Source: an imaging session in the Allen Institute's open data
# Seven unearned rewards: upper motor cortex peaks as the spout arrives and dims while the mouse drinks

This mouse was meant to steer a water spout with her own neurons. Instead the spout's command stuck at full speed, and seven times in a row the spout arrived about half a second after a tone, whatever the cortex did. She had only to lick. The session therefore says nothing about learning to control a machine. It offers a brief look at something the task normally hides: what the top of motor cortex does when a reward simply comes.

The tissue was brightest as the spout arrived and dimmest in the middle of drinking, while the tongue was still working at about seven licks a second. The spots that responded most at the start of a trial also tended to brighten most when the resting mouse appeared to fidget. And a fast, field-wide flicker, prominent at rest, was half as large during the rewarded trials. All of this rests on about a minute and a half of usable signal from one animal.

## The circuit and the experiment

Excitatory neurons in layer 2/3 of motor cortex combine input from sensory cortex, frontal cortex and thalamus. They excite one another and the layer 5 neurons that carry commands out of the cortex. Their cell bodies sit in neuropil, a dense mesh of dendrites and axons from near and distant cells.

The mouse was a ten-month-old female whose excitatory neurons made jGCaMP8s, a fast, sensitive protein that brightens with the calcium admitted by spikes (Zhang and colleagues, Nature, 2023). She was head-fixed under a two-photon microscope focused 125 µm deep in primary motor cortex, near the upper edge of layer 2/3.

In the usual task a tone starts a trial, and one chosen neuron's activity drives a spout towards the mouth, where the first lick releases water. Mice learn within minutes to raise that neuron's activity, while most of its neighbours change little (Daie and colleagues, bioRxiv preprint, 2026). Here the readout was set up to receive 239 outlined patches of tissue at once, with weights that were not preserved. It may have been a test of the apparatus.

Of those patches, 237 gave continuous signals. I call them sites, because each mixes any cell body it contains with the surrounding neuropil. Their average, the shared signal, probably reflects the neuropil more than the spiking of particular cells.

The recording holds 47 seconds of rest and then, about 27 minutes later, the task. Eight seconds into the opening trial the image went blank, and it did not return for good for about 46 seconds. Meanwhile a second trial began and was halted midway. Its last 13 seconds were imaged, with no tone and the spout parked within reach, and I call them the pause. Licks were monitored for the last eight of those seconds, and only one was registered.

Then came the seven rewarded trials, sampled about four times a second, with imaging ending two seconds into the last. Imaging and behaviour agreed in time to within a frame. There is no record of the pupil, face or limbs.

## The mouse kept pace with a spout she did not control

During the opening trial, in which no lick was registered, the spout's command varied between about 4 and 30 steps a second. After the image failed, the command settled at its ceiling, and it was still there when the image returned. On all seven rewarded trials the spout came within reach 0.44 seconds after the tone, with a spread of about a millisecond. Neural activity varied considerably between these trials, so it cannot have been setting the speed.

The mouse was ready nonetheless. Her tongue touched the spout 17 to 134 milliseconds after it arrived, and the delay from tone to first lick fell from 0.58 seconds on the first trial to 0.46–0.50 on the last three. The shortest delays are too brief for a reaction to the arrival itself. She probably began licking at the tone or on sensing the approach.

Each reward drew a bout of 15 to 22 licks lasting two to three seconds. Every bout slowed as it went, on average from 8.0 to 6.6 licks a second. Trials repeated every 4.3 seconds, so the cortex passed through a regular cycle of approach, drinking and a short wait.

## The field peaks at arrival and falls during drinking

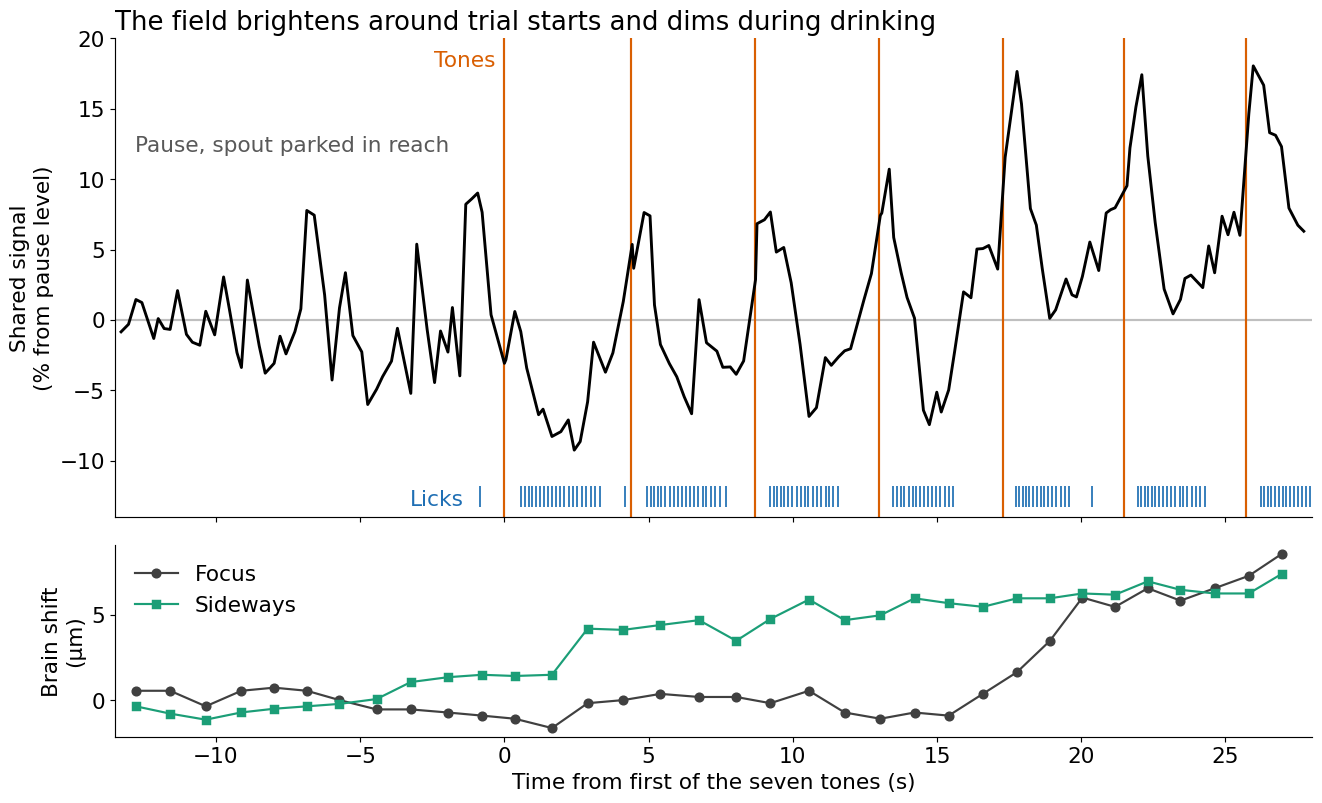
The shared signal followed that cycle. It typically peaked 0.47 seconds after the tone, around the first lick, and reached its trough at about 1.9 seconds. From the first 0.7 seconds of a trial to the middle of drinking it fell on all seven trials, by 10.8% of its baseline brightness on average and by 6.6 to 14.0% on single trials. None of 5,000 random shifts of the signal against the trials produced an average fall that large. Time within the trial, together with slow drift, predicted 83% of the signal's variance on held-out trials, against 38% for drift alone.

The rise was often under way by the tone. That need not mean anticipation, since the spout withdrew 0.18 seconds before each tone and so gave its own warning. While the focus was steady, the field as a whole only returned to its pause level between trials. The first of the seven tones drew very little rise. It followed the long interruption and, a second earlier, a surge that coincided with the lone lick of the pause.

The peak does not seem to require water. On the unrewarded opening trial, the field brightened by 13% just after the spout began to move. Scanning had only just begun, but its start caused no such overshoot at rest. The mouse may have been licking, since the lick sensor may not yet have been working. The likeliest source of the peak is a mixture of sensory input about the moving spout, arousal, and the movements of a mouse getting ready to drink.

The upper trace also seems to show a response growing with practice, because the peak climbs by 18 percentage points from the first trial to the last. But the trough climbs by 15, and the lower panel shows the focus sliding by about 9 µm, mostly over the last three trials. The brain also crept 7 µm sideways, which the outlines followed. Trough brightness tracked focus almost perfectly (correlation 0.97).

Focus is not the whole story. Over the first four trials, before it moved, the peak rose by 10 points and the fall within each trial doubled, from 6.6 to 14.0%. The fall then shrank again to 9.9%, leaving no reliable trend. Changing arousal may have contributed, but the climb cannot be counted as plasticity.

## The dimming reaches nearly every site

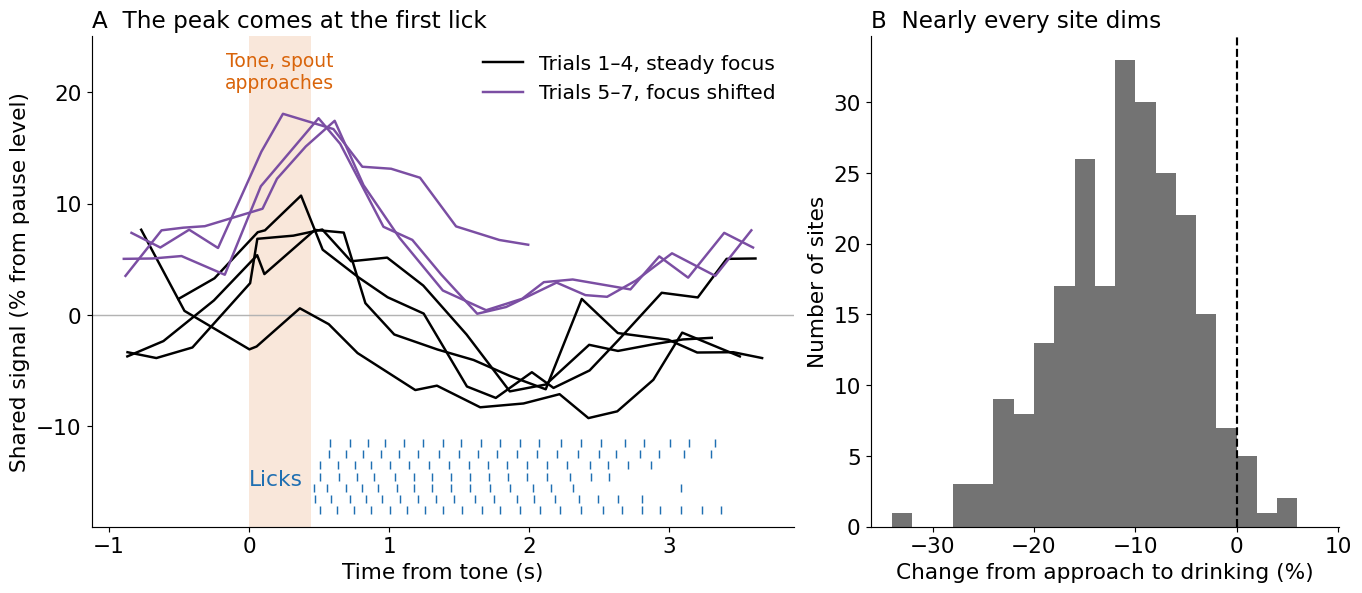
Of the 237 sites, 229 were dimmer during drinking than during the approach. The fall was individually reliable in 118, or 67 after allowing for the number of sites tested, and no site reliably changed the other way. The eight apparent exceptions look like noise: sites that seemed to brighten in one half of the trials dimmed by 10 to 12% in the other half, just like the rest.

A few sites nevertheless stayed bright well into the bout. From 1 to 2.3 seconds after the tone, the twelve that held up best, chosen on other trials, were still 8% above their level between trials, while the field was 4% below its own. Most were strong responders at the start of the trial, and even they faded before the licking ended.

Part of the field's fall was simply the end of the peak, but the signal also undershot. In the four trials with steady focus, mid-drinking brightness lay 5.6% below the pause level. This is a modest dip, only a little beyond the dimmest second of the pause itself, which was 4.5% below. Recovery did not wait for the tongue to stop. In all six fully imaged bouts, the trough came 0.7 to 1.2 seconds before the last lick.

Measured brain movement does not explain the cycle. Allowing for it left the fall intact on every trial, although position was sampled too slowly to catch the movement of single licks. Uniform stray light cannot explain it alone either, since the brightest third of sites, 2.4 times as bright as the dimmest third, lost 1.7 times as much light.

Two explanations remain. The neural one is that this patch of cortex loses drive once the mouse settles to drink. The rhythm of licking is known to be generated in the brainstem, and this field may be more concerned with limbs and posture than with the tongue. The other is blood. Vessels widen after a burst of activity and absorb more light, and such changes can rival population calcium signals even under a two-photon microscope (Yogesh and colleagues, eLife, 2025). A delayed dip that reaches almost every site and begins to recover before licking ends fits that account well. My guess is that the fast peak is neural and the undershoot is a mixture of the two.

## Trial starts and apparent fidgets favour the same sites

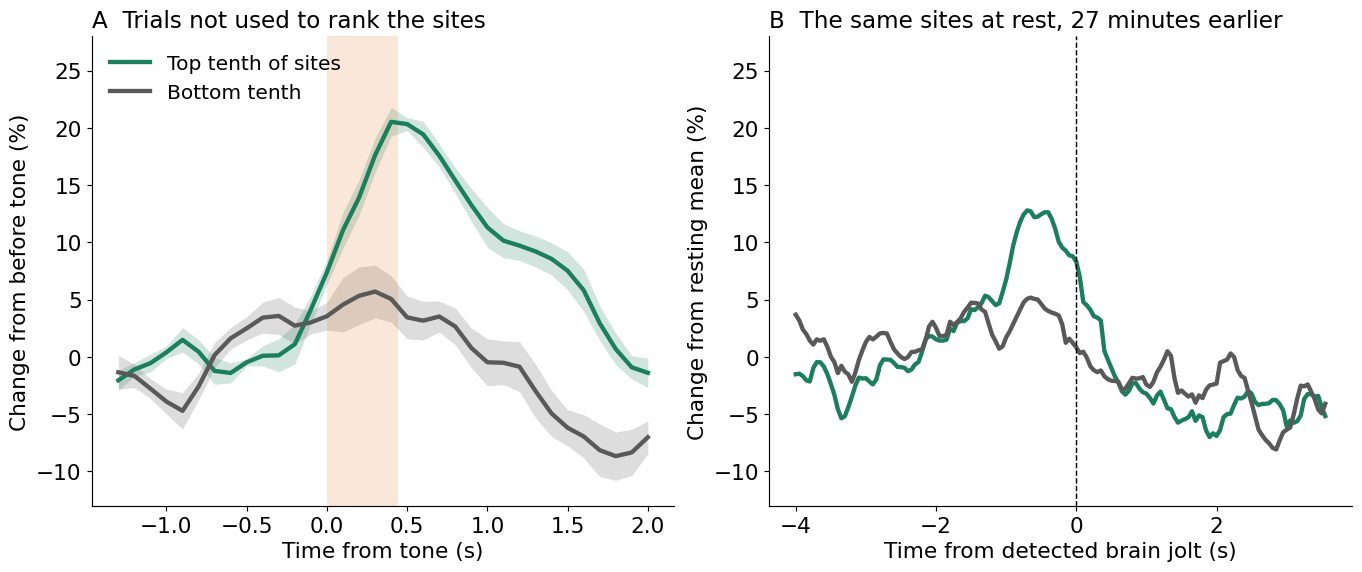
Although nearly all sites shared the dip, they differed consistently in how they entered a trial. Over the six trials that had a clear peak, the most responsive tenth, ranked on other trials, brightened by 15.6% from the wait before the tone to the second beginning just before arrival. The least responsive tenth changed by 1.5%. The shaded band in the left panel marks the spout's approach.

About a dozen sites had a trial-locked time course of their own beyond the shared signal, where two or three would be expected by chance. The clearest brightened around the first licks on all seven trials, by 11 to 56% above its mean. A different site gave large bursts before the last two tones, averaging 59 and 46%. It resembles the neurons active before trial onset that Daie and colleagues link to learning, but two bursts cannot establish that role.

The responsive sites could already be recognised at rest. Three times in the resting period the brain jolted sideways by a micrometre or two, probably because the mouse shifted her body. Position was read only about once a second, so the second before each detected jolt probably contains the movement itself. In that second the future trial-start sites brightened by 10.9% on average, against 4.5% for the other sites and 3.1% for the least responsive tenth. They outshone the others on all three occasions. Across all sites, the response to jolts correlated with the response to trial starts at 0.45.

This suggests that a trial start recruits cells and fibres that already take part in ordinary movement. After the two jolts that were followed for long enough, the field also undershot by 3 to 4%, with no water present, although one equally deep dip came without a jolt. A rise followed by a dip may be this tissue's general response to a brief action, and not a signature of reward.

There is a duller reading. Trial starts also nudged the brain, by about 0.8 µm and in the same direction as the jolts, and a site at the edge of a bright structure would respond to both for purely optical reasons. Sites sensitive to sideways displacement at rest did tend to rank high (correlation 0.36). Displacement alone should brighten some sites and dim others, so it explains the field-wide rise poorly, but it could account for part of the ranking. Allowing for it lowered the correlation between jolt and trial responses to between 0.3 and 0.4.

## At rest, a common flicker underlies rare large bursts

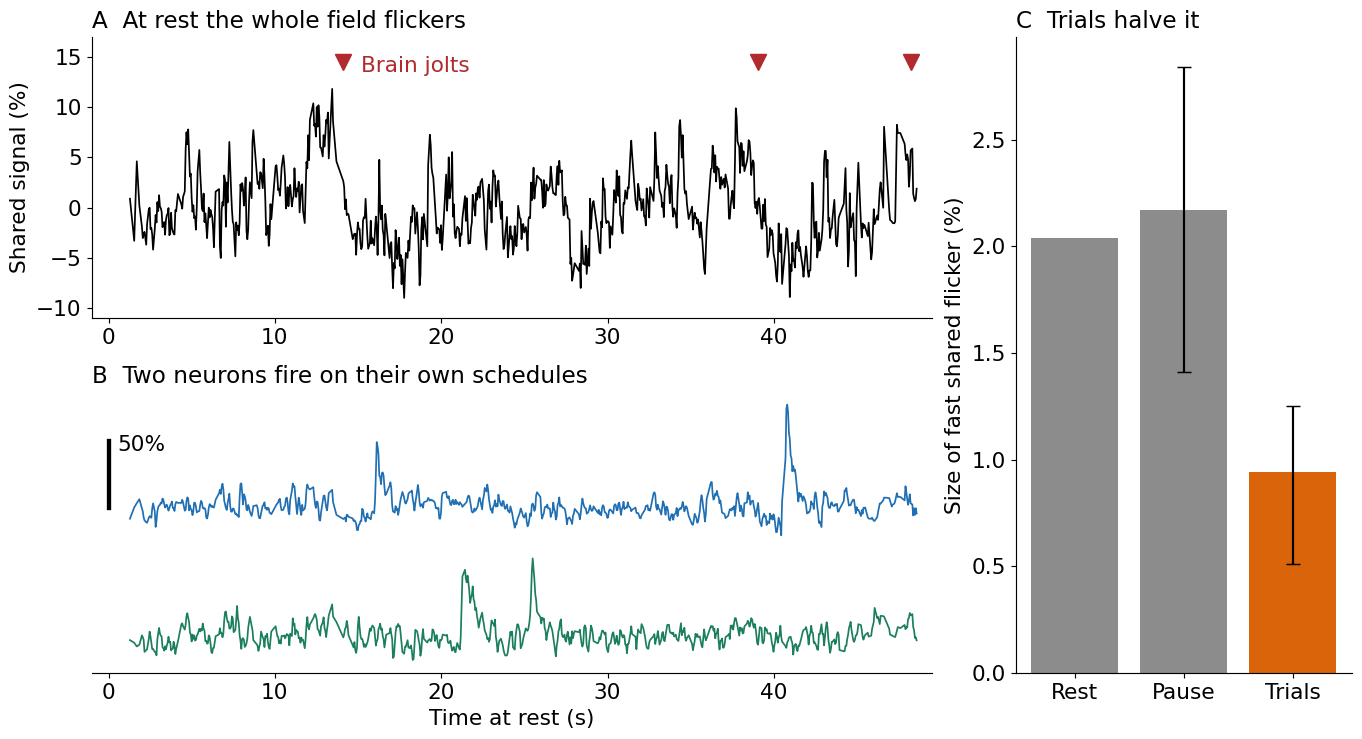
The resting field was never still. Its shared signal fluctuated with a standard deviation of 3.6%, three times what independent sites would produce. Two random halves of the field correlated at 0.84, and nearly every site followed the others weakly, with a typical correlation of 0.2. The fluctuations lost half their self-similarity in about 0.3 seconds, and their upward steps were sharper than their downward ones, as expected of calcium entering quickly and clearing slowly. They probably reflect volleys of activity across many axons and dendrites at once.

Large events in single cells were rare. Only six sites produced a transient standing well clear of their own noise in 47 seconds, against about one expected by chance, and none produced a comparable downward event. The two clearest neurons each burst twice, at different times. They brightened by 59 to 88% in their peak frames, a little less in the smoothed traces shown, and faded by half in 0.2 to 0.5 seconds.

This does not mean the other neurons were silent. Noise at a typical site was 14% per frame, enough to hide isolated spikes, and some outlines may have missed their cell bodies. The pattern nevertheless agrees with electrical recordings, in which layer 2/3 neurons of motor cortex fire only about 0.6 spikes a second in quiet mice (Schiemann and colleagues, Cell Reports, 2015).

## The flicker is half as large during the rewarded trials

The rewarded trials added a large, slow swing to the field but had much less fast jitter. Measured as the shared departure of each sample from its neighbours a quarter of a second away, the flicker was 2.0% at rest and 2.2% in the pause. It was 0.9% during the seven trials, and about the same during licking alone. The difference between pause and trials was unlikely to be chance (p about 0.02), and the noise private to each site stayed the same, so the microscope had not simply become quieter. Movement artefacts should, if anything, have grown during licking.

Trials were not a simple switch. The first half of the pause, at 1.2%, was already nearly as calm as the rewarded trials, while the opening unrewarded trial flickered almost as much as rest. The flicker may follow the mouse's state more closely than it follows the task.

Other work supplies a probable mechanism. In quiet, awake mice, cortical neurons undergo large, slow, synchronous swings in voltage. Movement and arousal suppress these swings, through sustained thalamic input and the release of acetylcholine (Poulet and Crochet, Frontiers in Systems Neuroscience, 2019). In layer 2/3 of motor cortex, Schiemann and colleagues found that movement reduced voltage fluctuations without changing the mean firing rate. The smoothing seen here is plausibly the optical counterpart of that change, although with no pupil or voltage recording it remains an inference.

If so, the dim field of a drinking mouse differs from the field of an idle one: it is somewhat darker but also flickers less. That matters for any interface that reads raw brightness from this tissue. The cycle of tone, moving spout and drinking was enough to swing nearly every site, typically by a tenth of its brightness, on trials in which the neurons controlled nothing.

